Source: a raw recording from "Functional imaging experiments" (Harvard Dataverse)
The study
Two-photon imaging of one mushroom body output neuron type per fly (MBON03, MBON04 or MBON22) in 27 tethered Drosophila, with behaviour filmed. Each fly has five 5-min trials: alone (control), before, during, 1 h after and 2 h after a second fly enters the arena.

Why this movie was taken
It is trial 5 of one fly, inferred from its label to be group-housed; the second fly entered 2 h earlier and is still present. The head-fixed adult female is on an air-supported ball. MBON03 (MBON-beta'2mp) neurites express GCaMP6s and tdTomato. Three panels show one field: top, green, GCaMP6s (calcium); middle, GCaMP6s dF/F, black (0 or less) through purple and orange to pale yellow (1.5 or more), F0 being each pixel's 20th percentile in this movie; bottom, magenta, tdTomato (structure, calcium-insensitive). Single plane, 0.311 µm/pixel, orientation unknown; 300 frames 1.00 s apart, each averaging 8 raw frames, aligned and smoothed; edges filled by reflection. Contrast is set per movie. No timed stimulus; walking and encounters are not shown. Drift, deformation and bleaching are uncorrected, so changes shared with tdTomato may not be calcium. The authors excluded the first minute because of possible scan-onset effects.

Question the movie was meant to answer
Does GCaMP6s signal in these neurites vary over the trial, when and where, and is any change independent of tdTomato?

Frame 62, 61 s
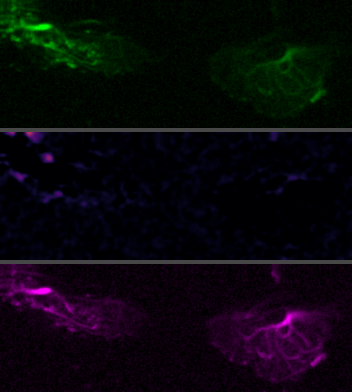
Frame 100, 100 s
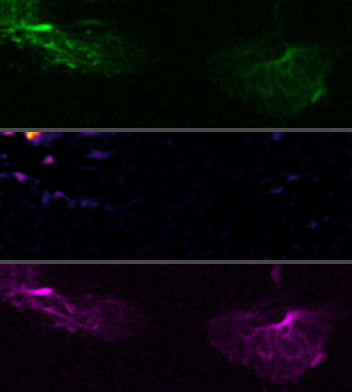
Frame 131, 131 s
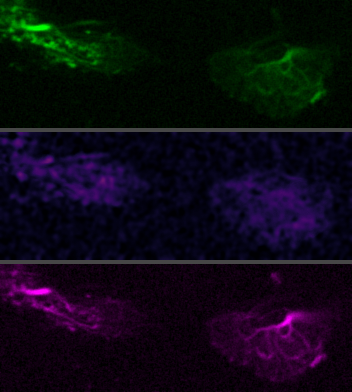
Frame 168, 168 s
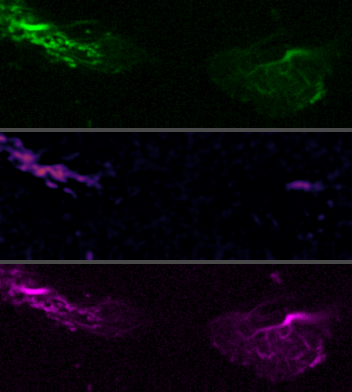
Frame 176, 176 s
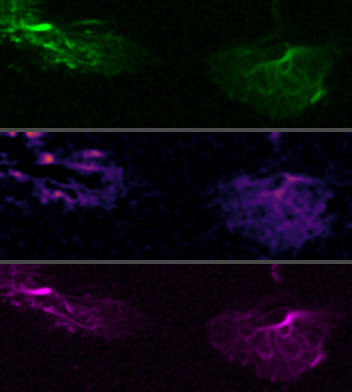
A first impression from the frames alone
MBON03 switches from a long quiet state to lasting bout-rich activity at about 123 s. In the frames, the fan is at or below F0 at 103, 112 and 120 s, clearly raised at 129-131 s and rarely silent for long afterwards. Earlier notes put the step within about one second at 122-123 s, with tdTomato up only a few per cent. The fan's GCaMP6s-to-tdTomato ratio was then about 40% higher for the rest of the movie than between 60 and 123 s. Bleaching cannot reverse like this, and one input volley would have cleared within seconds. My inference is a change of state: Kenyon-cell drive, dopaminergic tone, or a behavioural transition such as starting to walk or meeting the other fly. No stimulus is timed here, so the cause is open.

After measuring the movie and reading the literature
Memory neuron jumps from lull to lasting activity
In two of five recordings of one tethered fly, calcium in a memory-centre output neuron sank for about a minute, rose by about a fifth to a third within a few seconds, and then stayed about 40% above the lull for at least 100 seconds; why it did so was not tested.

What is missing comes first: no behaviour, no other fly and no recording of the inputs could be examined, so the cause of this change is untested. The image-based motion measures did not support a movement onset.

MBON-beta'2mp reads Kenyon-cell output in the beta'2 compartment and belongs to a glutamatergic group that promotes wakefulness and is driven by dopamine neurons (PMC4637407). A sustained change in its calcium could therefore reflect arousal.

The change is real in this recording. After a high start, seen in all five trials, and bouts until about 75 s, both arbors sink for about 50 s. Between 121.6 and 122.7 s the fan's green-to-red ratio goes from 1.09 to 1.34 of its earlier median while tdTomato moves by a few per cent; its mean to the end is 1.37 times that of 60-122 s. No later frame falls below the earlier median. All 32 of 32 fan patches rise, and clipping is negligible. Frames with nearly identical tdTomato images still differ by 38%. One regression with linear time reduced the step to 17%, and another left 29-30%; both overlap heavily with the step. Empty background rises too, in both channels, but by about a tenth of the fan's green change.

Could processing have made it? The dF/F colours depend on a per-movie percentile and on tissue position, so I did not use them; the step is in the green panel itself. Averaging eight raw frames and smoothing can blur an onset by about a second, hiding its true speed and order, but cannot create a three-minute difference. Single-plane excerpting leaves some out-of-plane risk.

The first reader's wording needs narrowing. The lull is not flat, scan-onset decay may deepen it, and a slow climb precedes the jump. What follows is mainly a raised floor. Fast rises are common, 21 in five trials; what is unusual is that this one holds. A sustained rise of 1.42 (next 100 s over previous 40 s) occurs in 2 of 5 trials, here and equally in 'during'; the others reach 1.05-1.17. The fan leads here but not in 'during'. Surrogate tests also gave small p values for boutons in other trials, so they are weak evidence.

Walking-linked rises in brain activity are known (PMC10168698), so a behavioural or arousal transition is the plain inference. Both large rises fall in trials with a second fly, but a third such trial lacks one. Aligning the deposited treadmill record with 122 s here and 168 s and 190 s in 'during' would test this. The source paper was not found.

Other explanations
1. Focal shift or deformation (about 5%): a 6-8 s rhythmic displacement makes the bright bouton patches in dF/F. Against: tdTomato-matched frames keep x1.38; a model trained on earlier frames predicts x1.00 over the whole period. For: over 60-185 s the 8-component version predicts 1.05, leaving 1.29, and position alone fits 59% of variance; adding linear time and 8 unnormalised components cut the step to 1.17. These regressors overlap with the step, so I weigh matching more. Single-plane imaging cannot exclude out-of-plane change altogether.

2. Background, laser or detector change (about 2%): empty background does rise all over the field in both channels at about the same time (at 122.7 s red +15%; in 'during' within about a second of the step), which is the first reader's own refuting condition in part. But green background rises 0.0016 against 0.0151 in the fan, tdTomato does not rise, and a gain change would act equally and at once on both arbors, which it does not.

3. Recovery from scan-onset decay (contributor, about 20%): all 5 trials start high and decay. It may deepen the lull but not make a one-second jump.

4. Chance in slow spontaneous fluctuation (about 25%): fast rises are common (21 in 5 trials), only their persistence is unusual, it was picked as the clearest trial, and the surrogate test gives small p elsewhere.

5. Encounter with the second fly (about 15%): the large sustained rises are in 2 of 3 trials with the second fly and 0 of 2 without; too few to test.

6. Lasting dopaminergic or plastic change without a behavioural change (about 10%): not excluded.

Rivals 3-6 concern cause and may overlap.

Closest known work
Nearest opened: PMC4637407 (Sitaraman 2015, passages opened): dopamine neurons to gamma5 and beta'2 activate the wake-promoting MBON-gamma5beta'2a/beta'2mp/beta'2mp_bilateral group. Same neuron group and an arousal role; differs in using artificial activation. Left as new: only the time course, a spontaneous rise within seconds that holds for 100 s or more, in 2 of 5 trials of one fly.

PMC10168698 (Aimon 2023, passages opened): brain-wide activity rises with spontaneous walking, mostly at or after walk onset, with mushroom body components among those listed. Same kind of state-linked rise; differs in not isolating MBON03 and in measuring behaviour.

PMC4416108 (abstract only): MBON-beta'2mp is odour-tuned and changed by learning.

PMC7582864 (abstract only): gamma-lobe activation with social experience; different cells.

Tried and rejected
My first draft called 'during' a weaker likeness; a 100 s measure shows it equal (1.42). An unusually fast onset was rejected: 3 s steps of 1.27-1.38 occur in all five trials. A general fan-first order was rejected: lag correlations peak at zero in all five trials. Image motion as a movement readout did not track the fan and was never validated. Detection of reflection-filled edges returned only zeros, so it says nothing. The unlisted behaviour movie could not be opened.

